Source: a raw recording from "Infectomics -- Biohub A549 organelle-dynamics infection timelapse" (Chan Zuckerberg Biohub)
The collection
Live A549 human lung adenocarcinoma cells carrying fluorescent reporters were filmed on Mantis, a combined label-free and light-sheet microscope, to follow organelles during infection. With this marker there are 45 dengue fields (five wells) and 9 uninfected control fields (one well). Fields of one well can overlap, so they are not independent replicates.
This movie: cells given dengue virus at MOI 5. Left panel, fluorescence: green is SEC61B (endoplasmic reticulum), magenta is pAL40 (viral infection reporter). The record does not explain how pAL40 works; from general knowledge, flavivirus sensors of this kind are anchored in the endoplasmic reticulum and move into the nucleus once cut by the viral protease. Right panel: label-free phase of the same field, one plane. There are 67 frames, 30 min apart, from 3 h to 36 h after infection, taking the archive's 'hours post perturbation' as the first frame; 0.227 µm per pixel. Fluorescence is a projection that may not span the whole cell depth, shown with gamma 0.7 and fixed contrast; the brightest parts can saturate. Bleaching, drift and focus are uncorrected. The field was not chosen for what it shows and may be uneventful.

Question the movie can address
Do the reporter's distribution, the endoplasmic reticulum and the cells' shape or number change over this period, and if so when and in which cells?

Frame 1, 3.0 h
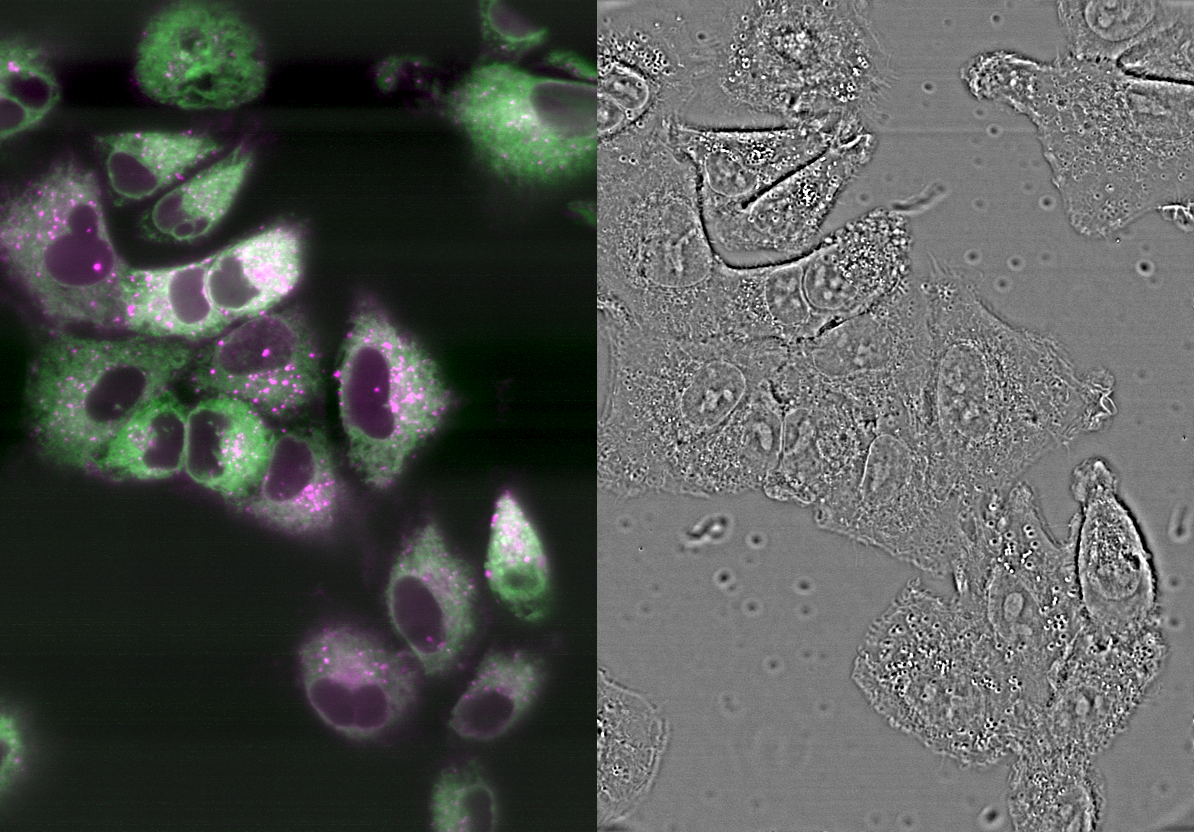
These A549 lung epithelial cells carry two reporters for following how dengue takes over the endoplasmic reticulum (ER). SEC61B, part of the channel that feeds new proteins into the ER, marks that network and the nuclear envelope continuous with it. Dengue is known to translate its polyprotein at ER membranes, where its NS2B-NS3 protease helps cut it, and to fold those membranes into replication compartments. If pAL40 works like similar sensors, cleavage would free its fluorescent part to enter the nucleus, so the test is whether nuclear signal rises above each cell's own starting level, and whether ER reorganisation or cell loss follows.

At 3 h the cells look intact: they lie flat and mostly in contact, with clear nucleoli and granular cytoplasm, and SEC61B outlines smooth or indented nuclei within a continuous ER. pAL40 is mainly cytoplasmic, partly overlapping SEC61B and partly in bright puncta clustered beside nuclei, probably lysosomes or reporter aggregates. Several nuclei already hold a weak, even signal, while others are darker. This early, that is more likely uncut-reporter leakage, background or out-of-focus light than viral cleavage. Reporter levels also differ greatly between neighbours, so brightness alone cannot identify infected cells.

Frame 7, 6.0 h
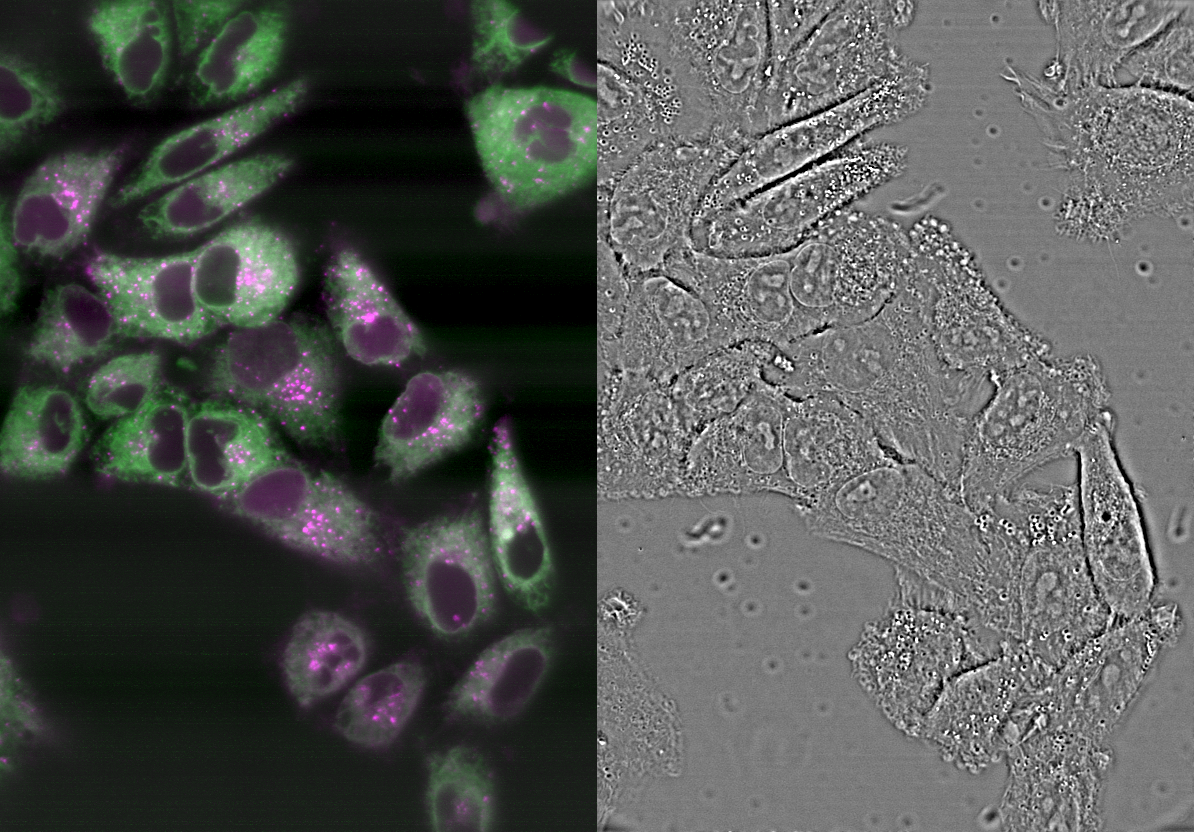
The cells are still cycling: five divisions finish within these three hours, adding cells and showing that early exposure to dengue has not broadly stopped mitosis here. The uppermost cell divides first, and the large left-hand cell rounds by 4 h and becomes two daughters by 4.5 h. Two more cells round at 5 h and split by 5.5 h, then a lower cell rounds at 5.5 h and yields a pair by 6 h. The daughters flatten again, so this rounding is mitotic, not virus-induced death. The uppermost cell had no clear nuclear outline at 3 h and was probably already entering mitosis.

During rounding, SEC61B ER clears from the chromosome region, then encloses two smaller nuclei. pAL40 puncta are shared between daughters and often gather beside the new nuclei. Daughter nuclei regain a weak pAL40 signal, probably from reporter leaking in or trapped as the envelope re-forms; cleavage need not be involved. Non-dividing cells show no clear nuclear rise or ER collapse.

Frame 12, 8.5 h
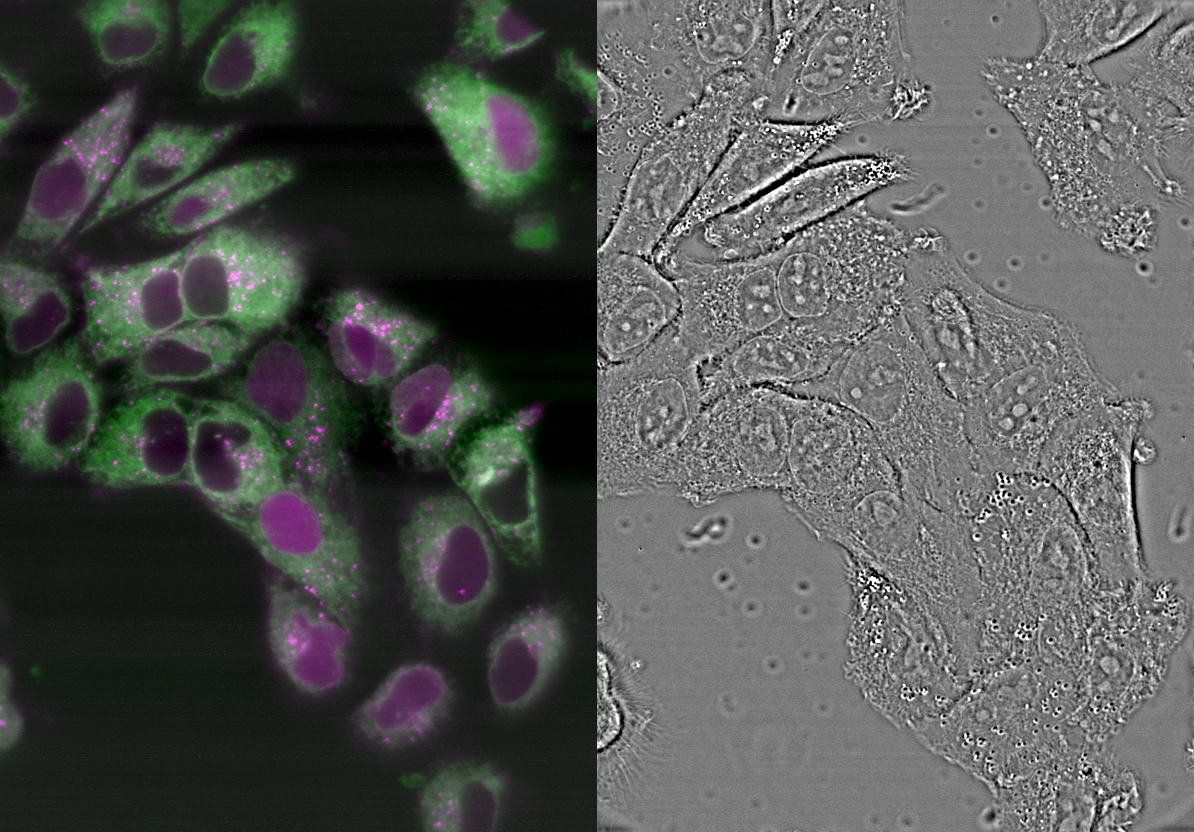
PAL40 is now building up inside some nuclei, the first change here that fits cleavage by the dengue protease. The clearest case is the flat cell at the lower edge of the central group: its nucleus brightens by about half from 7 h to 8.5 h without the cell rounding, while its cytoplasmic puncta fade. A freed fragment entering the nucleus would explain both, so viral polyprotein is probably already being made there.

The lower pair, probably the daughters born near 6 h, also gain nuclear signal beyond the weak post-mitotic level. The large cell at the upper right rounds at 6.5 h, respreads by 7 h with one visible nucleus, then brightens there; envelope breakdown could contribute, though the continued rise argues against leakage alone. Many neighbours keep dark nuclei, suggesting infection is uneven or out of step.

SEC61B still forms a continuous ER around intact nuclei, so the reporter shift precedes any obvious ER collapse. Spontaneous release is unlikely: nuclei do not fill over the same hours in three uninfected fields, all from one well. A similar reporter starts entering nuclei at about 8 h in dengue-infected U2OS cells (PMC9640912).

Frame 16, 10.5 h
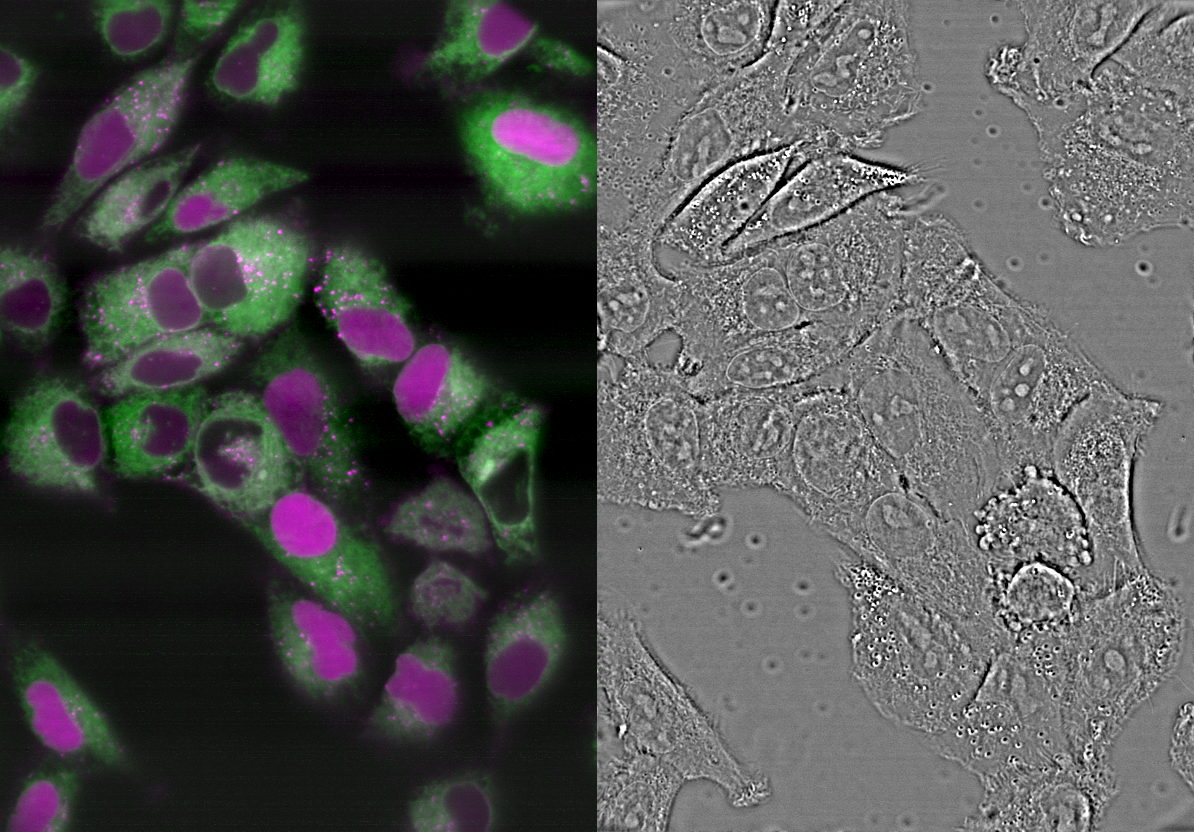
More cells are now moving pAL40 into their nuclei, as expected if dengue protease is becoming active in one cell after another. The large upper-right cell and the flat cell at the lower edge of the central group keep brightening, each roughly doubling since 8.5 h, and the lower pair follows. The two neighbours on the group's right side also roughly double, from fainter starts. Neither rounds in this interval, so envelope breakdown cannot explain the rise. Their cytoplasmic puncta persist, so those are probably not the main source of the nuclear signal.

At the lower-left edge, a cell whose nucleus already held some pAL40 rounds at 8.5 h and becomes two daughters by 9 h. Both daughter nuclei are filled and keep brightening, so early release need not stop mitosis.

Other cells, including the binucleate-looking one, show little change. The right-edge cell has a dense SEC61B patch beside a dark nucleus, so ER clumping alone does not mark cleavage here.

Just below it, a cell with a dark nucleus rounds at 10 h and becomes two by 10.5 h. Both blebbing and cytokinesis fit; respreading would confirm division rather than death.

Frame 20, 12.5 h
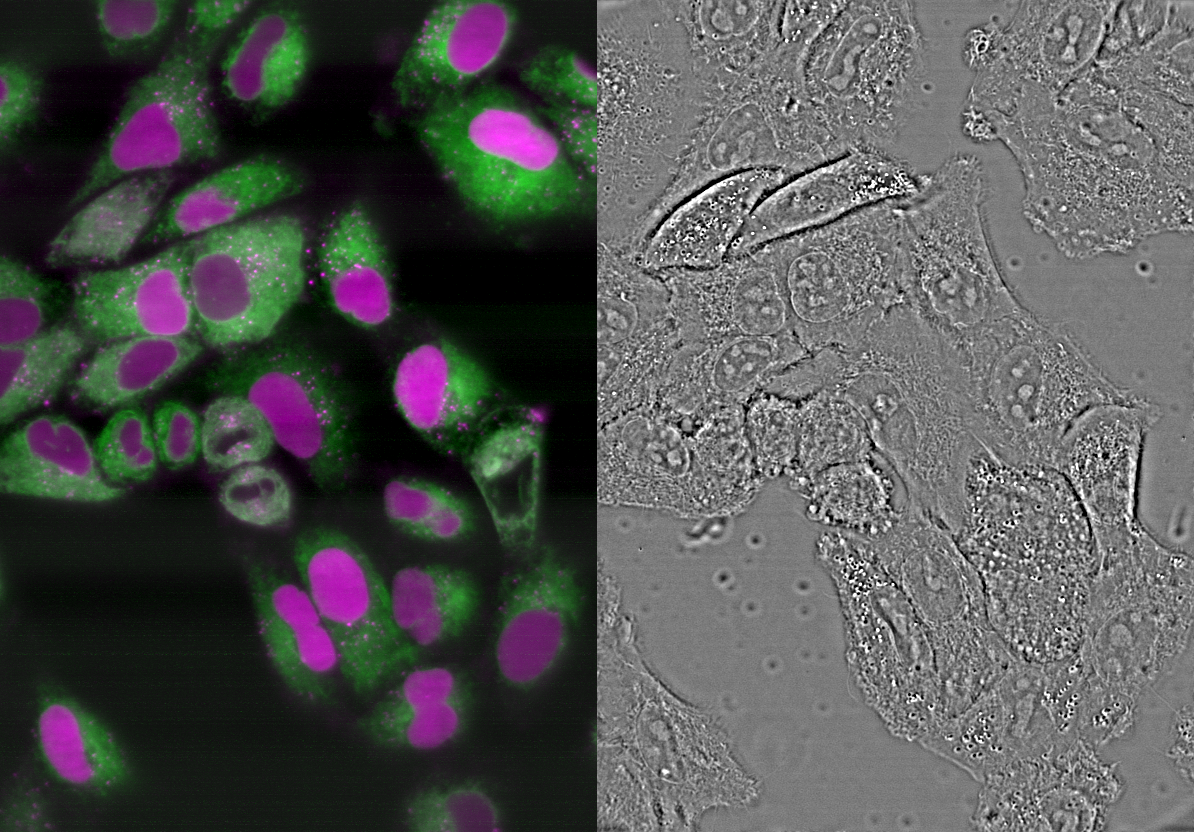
Cleavage-like pAL40 release keeps spreading while neighbouring cells still divide, so infection has not imposed a general cell-cycle block. The pair left unresolved at 10.5 h flattens again and re-forms nuclei by 11 h, confirming division rather than death. Their nuclei gain pAL40, although mitotic mixing could contribute. Two adjoining cells in the central group, both with indented nuclei, round by 12 h as SEC61B ER rings the chromosome region, then each yields two daughters by 12.5 h.

The cell I called binucleate-looking is more likely two touching cells: its left nucleus brightens without rounding while its partner stays dim, and a shared cytoplasm should supply both. The two right-hand neighbours also climb further, but the right-edge cell's nucleus remains dark.

Both nuclei of the lower pair become deeply constricted without rounding. Cytoskeletal or organelle pressure could cause this, and a viral effect is unproven. SEC61B shows no widespread ER collapse in strongly pAL40-positive cells.

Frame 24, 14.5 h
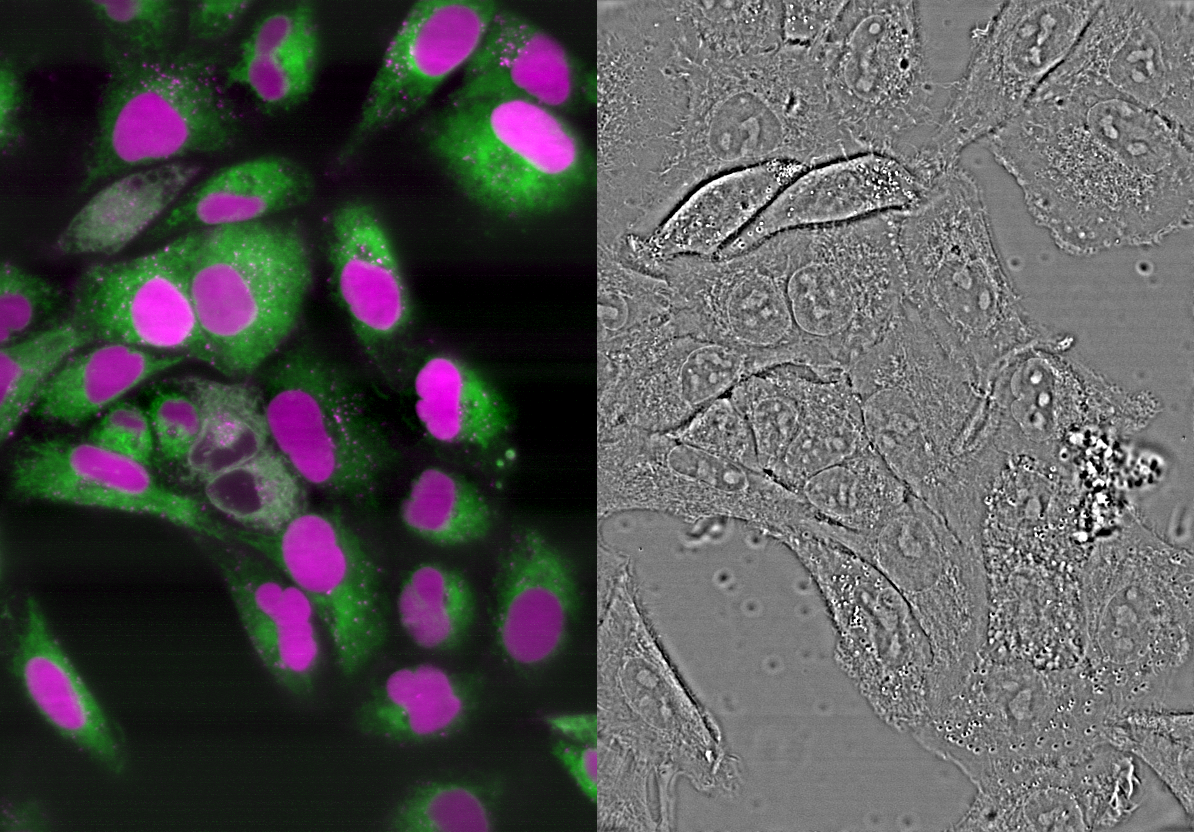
The first clear cell death comes without cleavage-like pAL40 release. The right-edge cell with the dense SEC61B patch keeps a dark nucleus, narrows by 13.5 h, then breaks into refractile blebs by 14 h as its ER signal largely vanishes. The abrupt blebbing suggests apoptosis, but whether dengue caused it is unknown; infection without reporter cleavage, bystander signals or unrelated stress all fit.

Release meanwhile continues: in the touching central pair the left nucleus becomes very bright and its dimmer partner now rises too, without rounding.

All four newborn central cells survive and respread. One sister pair keeps moderate nuclear pAL40, while the other stays dark as its ER spreads into a reticular network with puncta gathered beside the nuclei. Mitotic mixing alone therefore need not fill a nucleus; the first pair probably inherited already freed reporter.

Nuclear lobing deepens in the lower pair and appears in the bright right-hand neighbour, its cause still unclear. SEC61B shows no general ER collapse in pAL40-positive cells.

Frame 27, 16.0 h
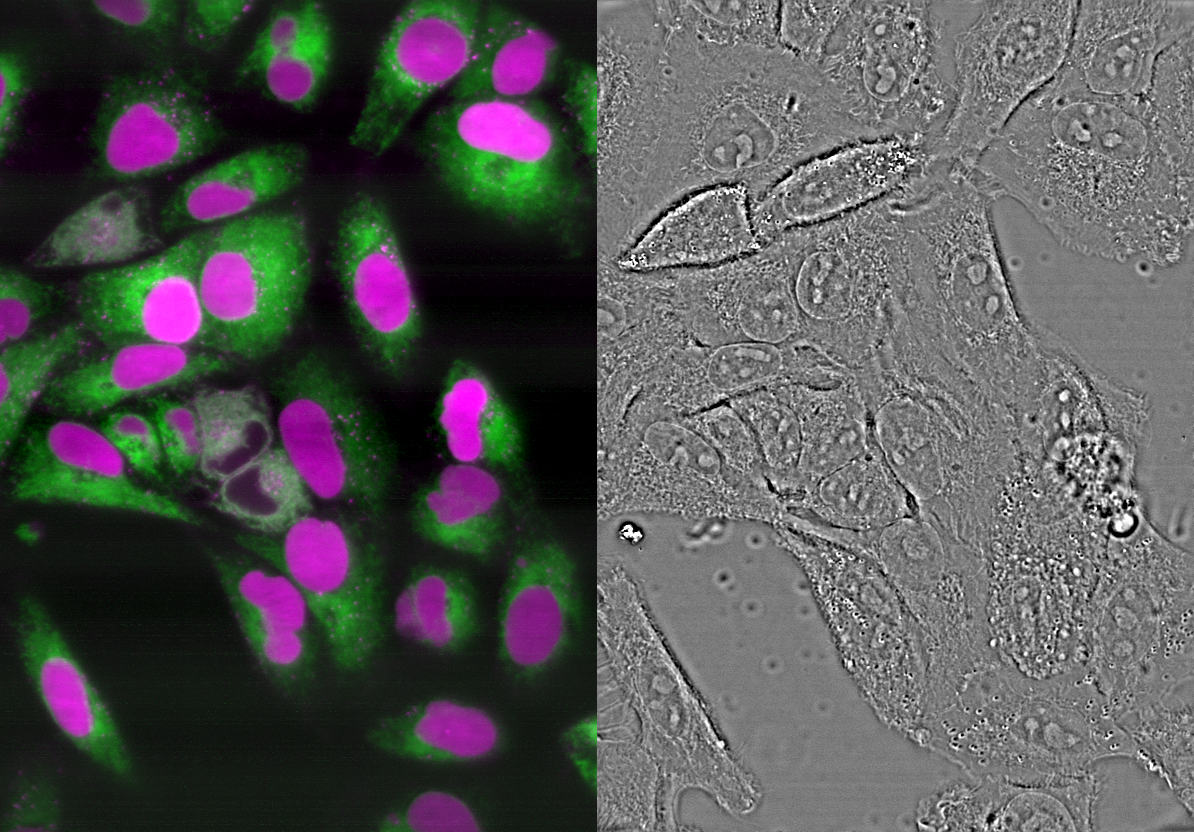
Most cells here now hold freed pAL40 in their nuclei, and this interval consolidates that state, with no clear new division or death. The dimmer nucleus of the touching central pair is catching up, gaining about 40% from 14.5 to 16 h, so release or import is still under way there. The dark-nucleus sisters serve as an internal reference: their pAL40 still follows the SEC61B network and nuclear envelope, as expected for uncut, ER-anchored reporter, whereas pAL40-filled cells keep little diffuse cytoplasmic signal beyond puncta. This contrast favours release from the ER over simple accumulation. The holdouts may be uninfected, late, or making too little protease.

Nuclear lobing looks dynamic. The lower of the two right-hand neighbours becomes deeply notched by 15 h, while a nucleus in the lowermost right-hand group smooths from lobed to oval by 15.5 h. Recovery argues against irreversible apoptotic fragmentation there and fits shifting cytoskeletal or organelle pressure.

The upper-left cell without nuclear release shortens by 15.5 h and stays contracted; pre-mitotic rounding, retraction or early stress could explain it. SEC61B still shows no general ER collapse.

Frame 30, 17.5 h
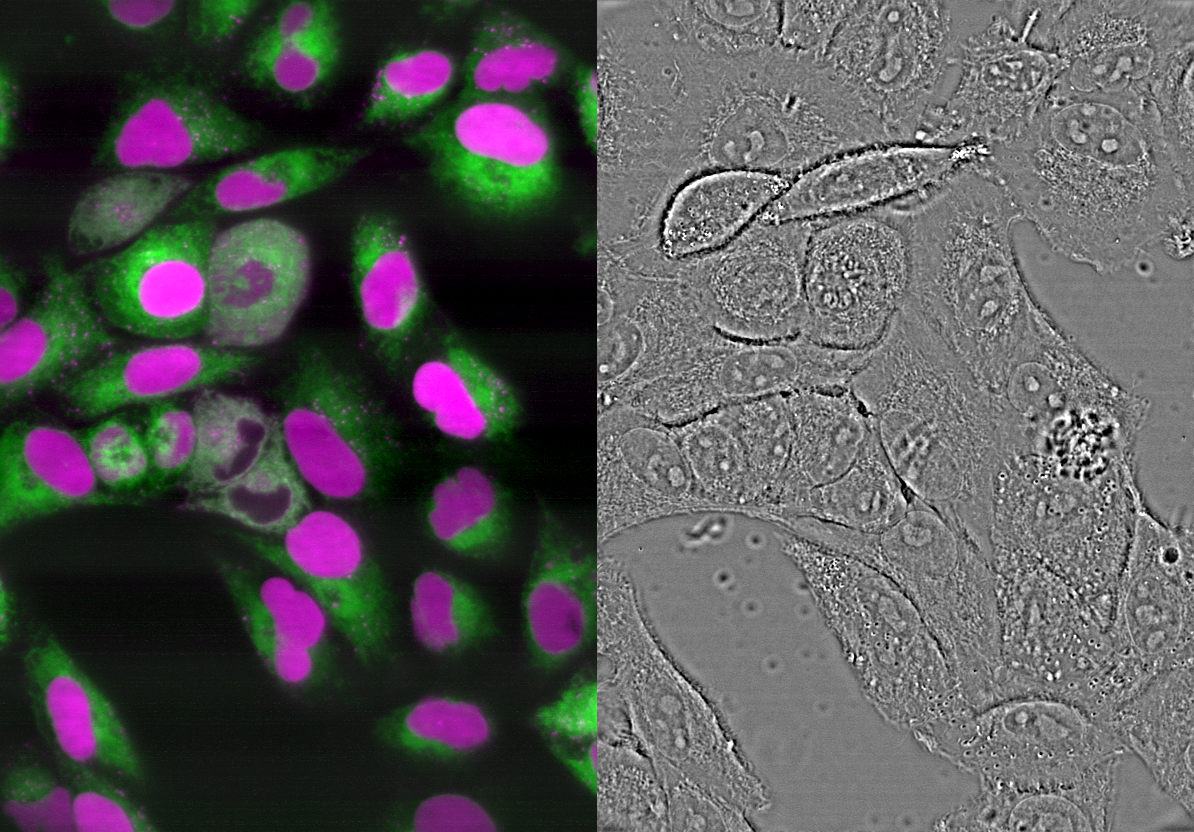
Freed pAL40 does not prevent cells here from entering mitosis. In the touching central pair, the right cell holds a filled nucleus through 17 h, then rounds by 17.5 h as the reporter disperses throughout the cell. SEC61B is excluded from a ring-like central zone, probably prometaphase chromosomes. Nuclear-envelope breakdown thus explains the sudden loss of nuclear signal, rather than any reversal of cleavage. The left partner keeps its filled nucleus, confirming two separate cells.

A filled cell near the top also rounds at 16.5 h and respreads by 17.5 h with a smaller filled nucleus, so reporter probably re-enters after mitosis; any sister may lie outside the field. At the bottom-left edge, another cell rounds at 16.5 h and two filled nuclei stand there by 17 h.

The dark-nucleus sisters stay dark, yet their nuclei are deeply indented beside SEC61B-rich cytoplasm, so indentation does not require reporter release. In the neighbouring sister pair, ER-rich material now overlaps the nuclei, either indenting them or lying above or below. The contracted upper-left cell has neither divided nor died, leaving its contraction unexplained.

